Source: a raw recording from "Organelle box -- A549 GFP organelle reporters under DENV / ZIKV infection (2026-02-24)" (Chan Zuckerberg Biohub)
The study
Live A549 human lung adenocarcinoma cells, each well carrying one GFP-tagged organelle marker (MAP4, TOMM70, VPS35, ATG101, RAB11A or PEX3), were imaged in 3D every 6 hours on a spinning-disk confocal in two uninfected wells, one dengue-infected and one Zika-infected condition. The collection allows organelles to be compared across conditions over time.

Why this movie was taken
It is one of 9 PEX3 fields from dengue well C6; nobody selected it for what it shows. Left: GFP-tagged PEX3, a peroxisome marker, as a maximum projection that may not span the full cell depth (gamma 0.7; brightest parts can saturate). Right: label-free phase of the same field, one plane, reconstructed from brightfield. There are 4 frames, at 0, 6, 12 and 18 h after the first frame; filming began a few hours after virus was added, dose not given. Scale: 0.352 µm per pixel. No channel reports which cells are infected. Contrast is fixed, with no added bleaching, drift or focus correction. Cells can move, divide or detach unseen between frames, and fields of one well may overlap.

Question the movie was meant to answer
In a well given dengue virus, do the number, brightness or distribution of PEX3-marked peroxisomes, or the cells' shape and density, change over 18 h, and if so how?

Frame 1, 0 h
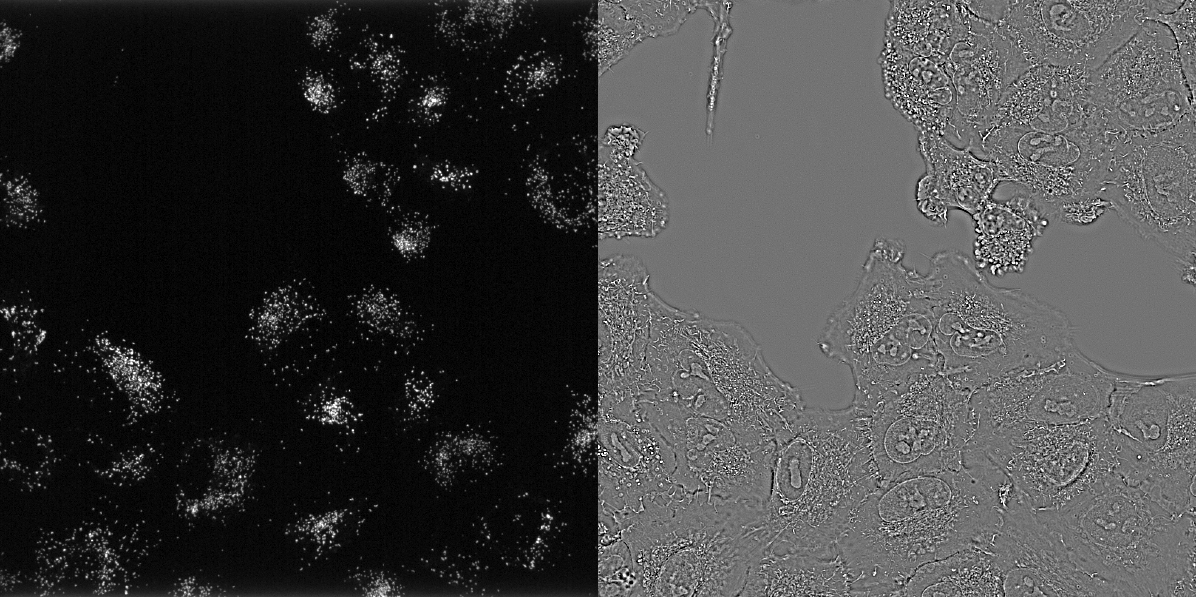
These A549 lung epithelial cells carry GFP on PEX3, a peroxisomal membrane protein that docks PEX19 as it delivers newly made membrane proteins. Each punctum is therefore probably one peroxisome or a tight cluster. Peroxisomes shorten very-long-chain fatty acids, make ether-lipid precursors, handle hydrogen peroxide and host MAVS, which triggers antiviral signalling. In other studies, dengue and West Nile capsid proteins bound PEX19 and peroxisome numbers fell, with weaker interferon induction. The experiment can test whether such a loss, or a redistribution, appears here.

A few hours after virus addition, the cells still have abundant, separate peroxisomes. Many crowd beside the nucleus, probably held near the microtubule-organising centre, while others scatter outward; some arrays curve around a dark, peroxisome-free nucleus. Cells differ in density and brightness, which could reflect reporter level, cell thickness or physiological state as easily as infection.

Most cells are flat, with clear nuclei and nucleoli, joined in sheets that border open substrate with thin, spread edges. A few compact, granular cells at the upper sheet's margin hold tightly packed peroxisomes; they may be stressed or simply poorly spread. Nothing here identifies infected cells, so this is an early reference point rather than an uninfected baseline.

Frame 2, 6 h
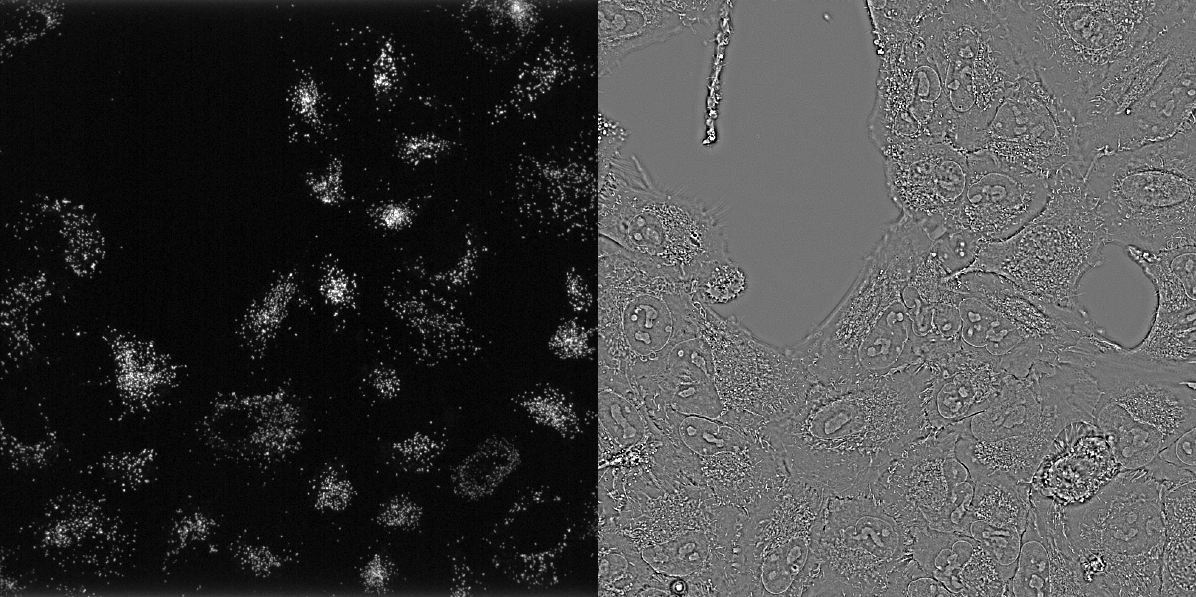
The A549 cells have spread and migrated into the gap, cutting bare substrate from about a quarter of the field to a sixth, so the upper and lower sheets now join across a bridge that leaves a small enclosed hole on its far side. The compact, granular cells at the upper margin are no longer recognisable; flat cells occupy that area. This favours temporary poor spreading over lasting damage, although cell identities cannot be followed across 6 h. More peroxisome clusters are in view, consistent with migration into the field, division or both.

Peroxisomes remain abundant and separate, with no general loss of PEX3 signal. Their arrangement still varies, probably following cell shape and microtubule layout. In a large central cell, probably one already present at 0 h with the same elongated nucleus, fine, dim peroxisomes that lay in a crescent beside the nucleus still mass on one side, but sparse puncta now ring the far side too.

One sharply outlined, apparently thickened cell in the lower sheet holds fine, dim peroxisomes in a shell around a sparse centre. A fan of fine fibres along one edge, probably retraction fibres, suggests it is rounding up, perhaps for mitosis, when peroxisomes usually disperse, though shrinkage before detachment remains possible. Infection cannot be inferred.

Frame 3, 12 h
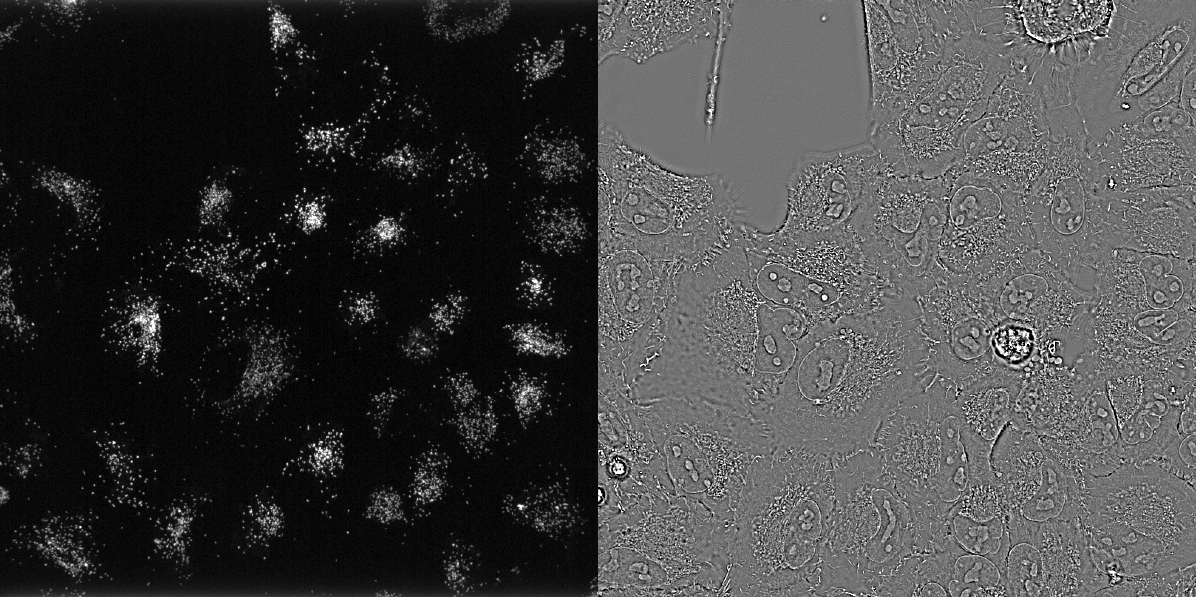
The A549 sheet keeps closing its wound-like gap: flat cells now occupy the lower part of the open area, and the small enclosed hole has closed to at most thin slivers, leaving about 9% of the field bare. Spreading, migration and probably division all contribute, so the population shows no general collapse.

Peroxisomes remain numerous and separate, without a field-wide loss of PEX3, but individual arrays rearrange. The large central cell, probably the same one as at 6 h, still masses its fine, dim peroxisomes on the same side of the nucleus, while most of the sparse puncta on the far side are gone. The array is therefore a crescent again, as at 0 h, which probably reflects reversible changes in microtubule organisation or nuclear position during movement.

The thick cell in the lower sheet is no longer recognisable, and its fate is unseen. Another thickened cell at the upper border has a similar peroxisome shell and longer, more numerous retraction fibres holding it to the substrate, which favours mitotic rounding. By contrast, a small, compact cell with bleb-like fragments beside it and hazy, dim PEX3 may be dying, though sitting above focus could also blur it. Neither can be attributed to dengue.

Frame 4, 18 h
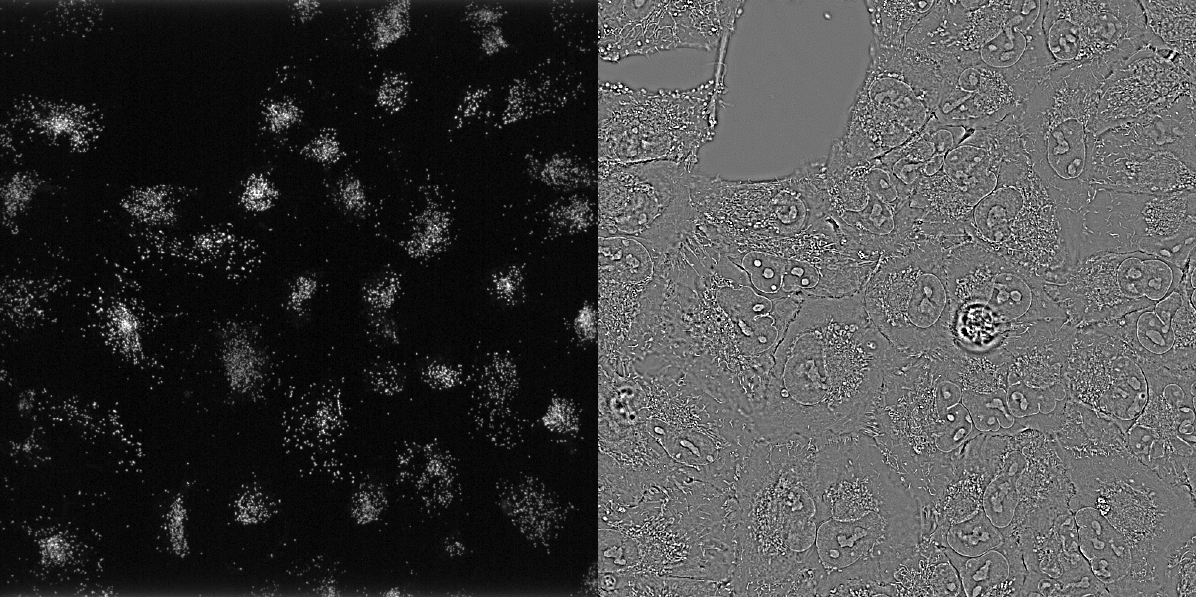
The A549 sheet continues to close its gap, leaving about 6% of the field bare. Cells have filled the lower notch, and a cell on the left has advanced, or entered from outside the field, until its edge meets the thin process of the upper cells. That process has kept much the same length and place since 0 h, so the cell has come to it, splitting off a small side opening. Spreading and migration therefore continue, with no general rounding or detachment.

PEX3-marked peroxisomes remain abundant and separate. The large central cell's dim crescent is now a more compact patch beside the nucleus; its detected puncta are about as many as before, which favours rearrangement over progressive loss. One short row of puncta lower in the sheet may be peroxisomes along a microtubule, or an elongated one.

The thick upper-border cell has given way to flat cells, compatible with completed mitosis, although division and daughters cannot be traced. The compact cell, probably the same one, now overlaps a flat neighbour's nucleus, still has not respread and shows about half its earlier PEX3 signal. This strengthens the case for dying, cause unknown, though focus may contribute.

Over 18 h, puncta density in cell-covered area stays near 6 to 7 per 100 µm², so no field-wide peroxisome loss is evident. Without an infection marker, loss in a minority of infected cells cannot be excluded.

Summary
A549 cells form an epithelial sheet that spreads over free substrate. Their peroxisomes handle lipids and peroxide and host MAVS signalling, and are probably positioned by microtubules and cell shape. At 0 h, two sheets faced an open gap, and PEX3 puncta clustered beside nuclei or scattered outward. By 6 h the sheets had joined and compact cells at the upper margin had given way to flat ones. By 12 h the lower gap and a small enclosed hole had largely filled, and by 18 h the remaining gap was smaller still and crossed by a thin process present since 0 h. Bare substrate fell from about 26% to 6% of the field. More peroxisome clusters came into view, consistent with migration, division or both. Thickened cells with shell-like peroxisome arrays, seen at 6 h and 12 h, were probably mitotic, but no division was captured. One compact cell, present at 12 h and probably again at 18 h, may be dying. Peroxisomes stayed abundant and separate throughout, while individual arrays rearranged.

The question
The movie answers partly. PEX3 puncta stayed near 6 to 7 per 100 µm² of cell-covered area in all four frames, and typical puncta dimmed by only a few percent, no more than in uninfected fields, so there was no field-wide loss. Distribution varied from cell to cell and kept changing, without a shared shift toward clustering or scatter. Cells spread and became more closely packed (roughly 26 nuclei in view at 0 h, about 40 at 18 h, by eye), without general rounding or detachment. Puncta per PEX3 cluster, a rough stand-in for a cell, fell by about a fifth as clusters became more numerous, but did not fall appreciably in two other fields of this well, so this is not a well-wide loss. In three fields from two uninfected wells the sheet also closed, and puncta density rose by 10 to 27%, against a change of -7 to +6% in three dengue fields. One dengue well with unequal crowding cannot tie that small difference to virus. Infected cells are unmarked and the dose is unknown, so loss in a minority, or later, remains possible: in Zika-infected human fetal astrocytes, a 60 to 70% loss was reported at 48 h [PMC6678468].

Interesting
1. A large, flat cell, probably the same one from 0 to 18 h, keeps unusually fine, dim peroxisomes in similar numbers while its array goes from a crescent to a partial ring, back to a crescent, then a compact patch. Low reporter expression, smaller peroxisomes or infection could explain the dimness; because it was there from the start, progressive loss is unlikely, but confidence in any cause is low. Frequent imaging, then PMP70, catalase and dengue NS3 staining, would separate them.

2. The thickened cells at 6 h and 12 h hold peroxisomes in a peripheral shell, which could help share them between daughters. Mitosis is moderately likely, since both bear probable retraction fibres; a rounded cell with a similar dim shell in an uninfected field shows that virus is not needed. A DNA marker and imaging every few minutes would test it.

3. The compact cell appears to stay within or on the sheet for at least 6 h as its PEX3 falls by about half, which could mean slow death with delayed extrusion. Confidence is low, because focus could contribute and identity is inferred. Caspase and membrane-permeability dyes with full-depth stacks, plus NS3 staining, would test death and its link to infection.

